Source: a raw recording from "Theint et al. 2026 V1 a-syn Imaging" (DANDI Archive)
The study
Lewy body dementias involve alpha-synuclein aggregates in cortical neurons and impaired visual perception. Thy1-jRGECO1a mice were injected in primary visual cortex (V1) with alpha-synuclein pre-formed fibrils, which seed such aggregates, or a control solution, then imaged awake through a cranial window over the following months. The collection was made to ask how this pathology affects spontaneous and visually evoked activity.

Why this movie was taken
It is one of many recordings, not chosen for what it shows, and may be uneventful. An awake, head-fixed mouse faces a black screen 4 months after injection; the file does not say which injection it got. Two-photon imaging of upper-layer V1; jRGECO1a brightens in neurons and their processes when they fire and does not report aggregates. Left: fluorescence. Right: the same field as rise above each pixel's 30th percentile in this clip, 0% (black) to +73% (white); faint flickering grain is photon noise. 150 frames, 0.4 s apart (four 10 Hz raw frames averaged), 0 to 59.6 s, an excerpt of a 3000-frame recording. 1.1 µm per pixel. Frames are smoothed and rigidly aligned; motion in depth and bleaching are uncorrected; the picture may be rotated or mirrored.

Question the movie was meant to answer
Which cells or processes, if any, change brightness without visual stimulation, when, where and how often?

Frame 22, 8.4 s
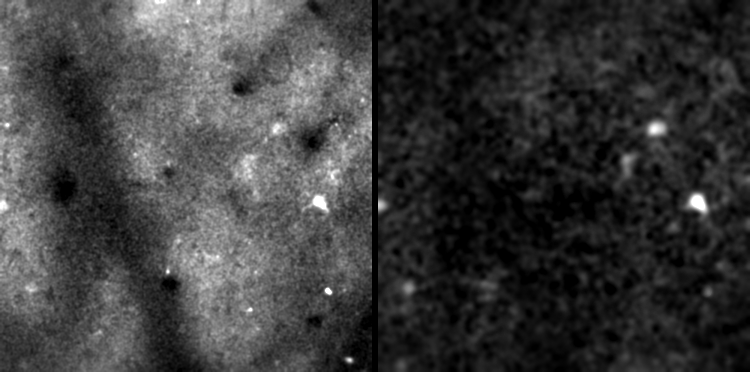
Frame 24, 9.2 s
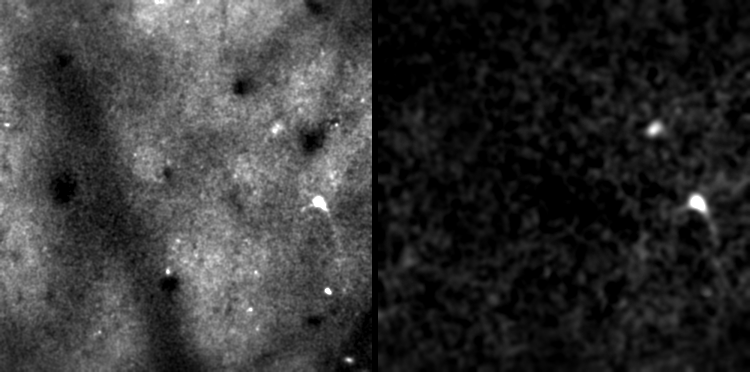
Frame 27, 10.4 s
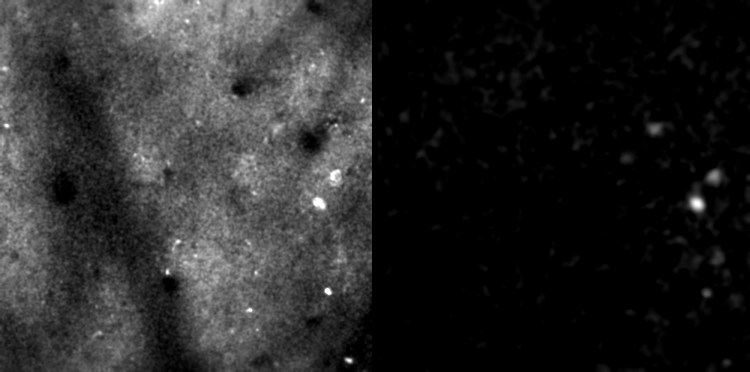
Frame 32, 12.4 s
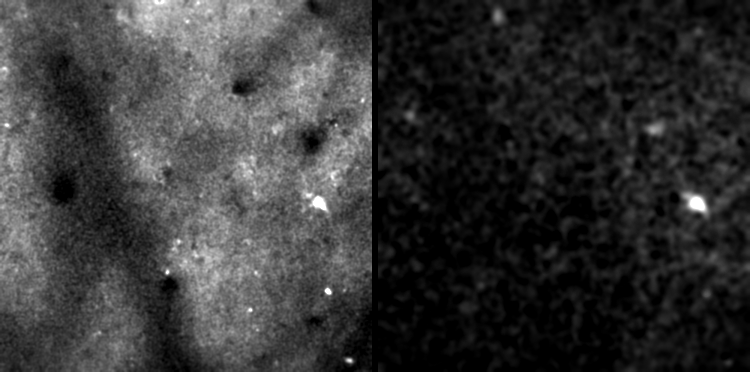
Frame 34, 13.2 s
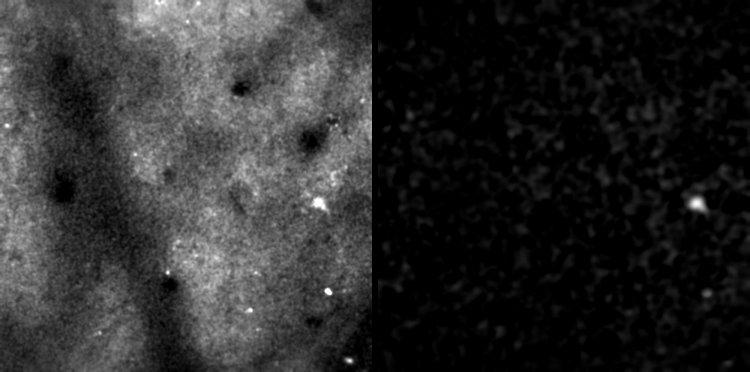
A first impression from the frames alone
One neuron holds a near-ceiling calcium signal for over 7 s while other elements fire briefly. Frames: it stays bright from 6.0 to 13.6 s with short dips, well beyond neighbouring transients, yet its later rises end within about a second. Known: the indicator decays in a fraction of a second after a brief response, so renewed spiking is likely. Inference: a transient up-state, strong input, high excitability or impaired calcium handling. The fast later decays argue against permanently slow clearance. It begins during tissue movement, and display saturation hides its temporal structure.

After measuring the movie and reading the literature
One neuron stays active about eight seconds
In an awake mouse facing a black screen, one visual-cortex neuron stayed raised and fluctuating for about eight seconds, probably by firing repeatedly, and similarly long though weaker episodes appear at a few spots in another mouse of the same study.

One neuron at the right of this field stayed bright from about 5.6 to 14 s, then returned to brief events: soma above 35% over baseline for 22 consecutive frames, with its dendrites lit. This is one cell and one episode. What caused it is untested: there is no behaviour, spike, injection-group or aggregate information.

The flat, near-ceiling look is a display effect, as up to 84% of soma pixels are clipped. A rim of never-clipped pixels shows a raised but fluctuating signal, dropping to 0.21 at 10.4 s and back to 0.48 one frame later. Its unbroken half-maximum run is only 4.4 s, or 8.0 s if one-frame dips are bridged.

Focus was the main worry, since onset overlaps an image disturbance and a field-wide change template tracks the cell (r = 0.80; 0.69 in distant pixels). Sixty-four fixed puncta are displaced in frames 13-19 but normal in frames 25-35, when the cell is still bright, and its centroid matches its later events. Motion may shape the first seconds but not the whole episode.

Renewed firing is the best reading. The indicator's published half-decay in Thy1 lines is 0.11-0.18 s; 7 of 9 later rim peaks of this cell halve within 0.8 s. Dips with recovery require fresh calcium entry. Movement or arousal could be the trigger, but the evidence is weak: the field brightens at 4.8 s, yet only 3 of 13 bright spots rise then, within the usual range, and the cell does not follow image correlation outside the episode (r = 0.09).

It is long, but not unique. With a strict 45% threshold, none of 964 spots in five other movies exceeds 2.0 s, against 8.0 s here. With measures matched to the unclipped rim, 0 to 2 of 377 other bright spots equal it, depending on how dips are treated, all in mouse 598. In share of peak held over the best 8 s, the rim (0.72) exceeds all 377 (best 0.66). The spots are not verified cells and the event was picked for being striking.

Averaging four frames can merge bursts and clipping flattens the top, but neither would create a 20-frame elevation in one cell. A link to alpha-synuclein cannot be tested; the study's title reports hypoactivity, and another fibril model shows raised activity with unchanged decay. The source text was unavailable. The nearest paper opened, PMC5030095, already reports that some V1 excitatory neurons are active with locomotion in darkness; what remains is a well-measured single example.

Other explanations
1) Depth motion as main cause: about 5%. For: onset overlaps image change; template correlation above. Against: puncta normal in frames 25-35, three of four vessel lumens steady, same centroid. A contribution in frames 13-21 is not excluded. 2) Display clipping: explains the flat top and lengthens the panel's half-maximum run (8.8 against 4.4 s unbroken), not the elevation. 3) Slow clearance or calcium-handling failure: about 8%; against are sub-second falls and re-rises. 4) Movement or arousal drive: about 40%; onset near image disturbance and field brightening at 4.8 s, and a second rise at a small disturbance near 53 s, but synchrony of other spots is not above chance. 5) Alpha-synuclein-related excitability: about 5%, untestable; the study's title reports hypoactivity. 6) Interneuron or unusual cell type: undecided. 7) Epileptiform event: unlikely; local neuropil rises only a few per cent on average.

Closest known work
Nearest opened: PMC5030095 (passages). Same: spontaneous, behaviour-linked activity of V1 excitatory neurons in awake mice, 28% locomotion-responsive in darkness. Differs: GCaMP6f, running recorded, population measures. Left as new: only one described 8 s episode with its unclipped trace, without behaviour. PMC8643497 (passages): fibril-seeded mice, raised spontaneous and whisking-linked activity, larger transients, unchanged decay; differs in indicator (GCaMP6s), striatal injection, area and known group. PMC6181368 (passages): indicator half-decay. PMC11785254 (passages): no matching event seen. Abstract only: PMC5946730, PMC11733020, PMC8651654.

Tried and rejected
First motion script failed on a library argument and was rerun. The depth template also picks up neuropil activity and the cell's dendrites; it was repeated in distant pixels and supplemented by puncta and lumens. The claim that no other spot exceeds about five seconds was dropped after matched, unclipped and gap-tolerant measures. The movement link was lowered after the synchrony test. Soma decay times inside the episode rejected because of clipping. The rim-versus-panel '8 s mean' in a check mixes units and was ignored. Spots are automatic maxima, not verified cells. Projection and excerpting: frames are four-frame averages, aligned, smoothed and clipped; averaging can hide sub-0.4 s gaps and so merge bursts, clipping flattens the top, and the one-minute excerpt cannot give recurrence. None of these would create an elevation confined to one cell for 20 frames. The right panel is not used for the rim trace. 10 Hz traces and the rest of the 3000 frames were unavailable.

